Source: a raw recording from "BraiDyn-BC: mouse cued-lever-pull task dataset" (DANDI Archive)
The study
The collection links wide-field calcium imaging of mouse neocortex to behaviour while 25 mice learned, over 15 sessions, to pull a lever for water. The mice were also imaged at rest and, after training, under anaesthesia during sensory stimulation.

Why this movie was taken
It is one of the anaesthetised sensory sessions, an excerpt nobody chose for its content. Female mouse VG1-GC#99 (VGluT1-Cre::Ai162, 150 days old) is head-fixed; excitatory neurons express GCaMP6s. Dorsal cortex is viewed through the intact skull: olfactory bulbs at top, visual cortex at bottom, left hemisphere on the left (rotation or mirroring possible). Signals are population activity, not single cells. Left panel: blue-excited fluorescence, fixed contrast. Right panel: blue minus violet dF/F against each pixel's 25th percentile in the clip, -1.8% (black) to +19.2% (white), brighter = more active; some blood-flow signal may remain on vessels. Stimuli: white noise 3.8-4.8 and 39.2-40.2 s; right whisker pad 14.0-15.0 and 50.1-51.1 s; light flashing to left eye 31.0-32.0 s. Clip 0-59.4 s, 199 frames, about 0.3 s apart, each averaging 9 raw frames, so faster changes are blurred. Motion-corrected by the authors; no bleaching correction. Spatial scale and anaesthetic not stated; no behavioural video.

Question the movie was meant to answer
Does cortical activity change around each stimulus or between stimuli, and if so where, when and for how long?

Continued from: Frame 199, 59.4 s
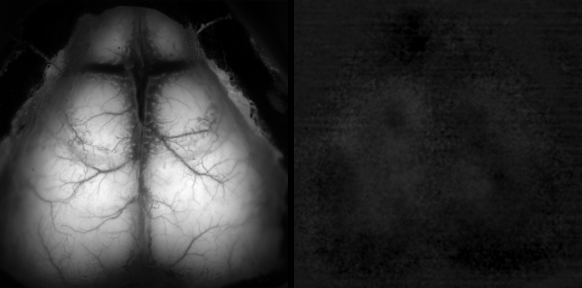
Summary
Under anaesthesia, excitatory neurons of both hemispheres alternate between near silence and large shared bursts, probably up and down states carried by recurrent cortical excitation and aligned by callosal or thalamic links. Nine bursts appeared, peaking at about 1.5, 4.8, 12.6-12.9, 14.7-15.0, 19.2, 26.1, 32.7, 40.5-40.8 and 49.8-50.7 s. Most unprompted bursts rose first in medial parietal and midline cortex; the ninth began in frontal and right parietal cortex. Lateral frontal and somatosensory cortex joined some bursts fully and others barely. Most bursts faded within two to three seconds, largely GCaMP6s decay.

Beneath the bursts, anterolateral frontal cortex fired repeatedly on both sides throughout the clip, in brief events often one to three seconds apart (for example 6.9, 16.2, 21.3, 24.6, 30.6, 35.4, 41.7, 43.5, 46.5, 51.6, 55.5 and 57.0 s). The clip ends with a faint frontal and parietal rise whose outcome is unseen. The olfactory bulbs followed a different, often asymmetric course.

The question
Largely yes, with few trials. Activity changes between stimuli: unprompted bursts at 1.5, 12.6, 19.2 and 26.1 s cover much of both hemispheres. Around each stimulus, the expected sensory area also rises in the first or second sample after onset. Light: right visual cortex alone at 31.2 s, ahead of a burst that spreads forward and peaks at 32.7 s; right visual activity lasts until about 39 s. Noise: both posterolateral, probably auditory, margins at 3.9 and 39.3 s, with parietal cortex, then a burst. Right whiskers: a left, probably barrel, patch at 14.1 s just before a burst, and again at 50.4 s, when left barrel and frontal cortex rise while the right side does not, on top of a burst that began at 48.6 s. Another anaesthetised mouse of this dataset shows the same right-visual start after a left-eye flash, bilateral edge spots after noise and left lateral excess after right-whisker stimulation. What remains open is whether the stimuli triggered the wider bursts: a trigger is most convincing for light, plausible for the first whisker stimulus and both noises, and excluded for the second whisker onset. In other work, stimuli do start cortex-wide slow waves from the matching sensory area [PMC9722264].

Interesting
1. Anterolateral frontal cortex activates on both sides more than twenty times, during quiet and during the decline of bursts. This could be a separate frontal-motor circuit, or activity accompanying small movements or lighter anaesthesia: a detail beside the head shifts slightly at several events (21.6, 24.6, 30.6, 43.8, 46.8, 51.6, 55.5 s) but not at others (35.4, 41.7, 57.0 s). I am sure of the pattern, not its cause. Test with EMG, body video and EEG at controlled depth.

2. Visual ovals and retrosplenial cortex stay dimmer during many bursts (12.3, 25.8, 41.1 s), yet right visual cortex leads and outlasts the seventh burst after the flash, with a right-only second rise at 36.0 s. Visual neurons may be weakly coupled to the global burst but able to sustain their own activity. Confidence is moderate; skull optics or blood flow could contribute. Test with many flashes to each eye, area mapping and electrode recordings.

3. Right posterior cortex is already active at 0.0 s, at about 4.5% against 1% on the left, almost the level and asymmetry seen about six seconds after the later flash began. In this clip and two other sessions the stimuli follow a fixed order of noise, whisker, light, so a flash probably preceded the first noise. An earlier flash is the likely cause; the stimulus log would settle it.

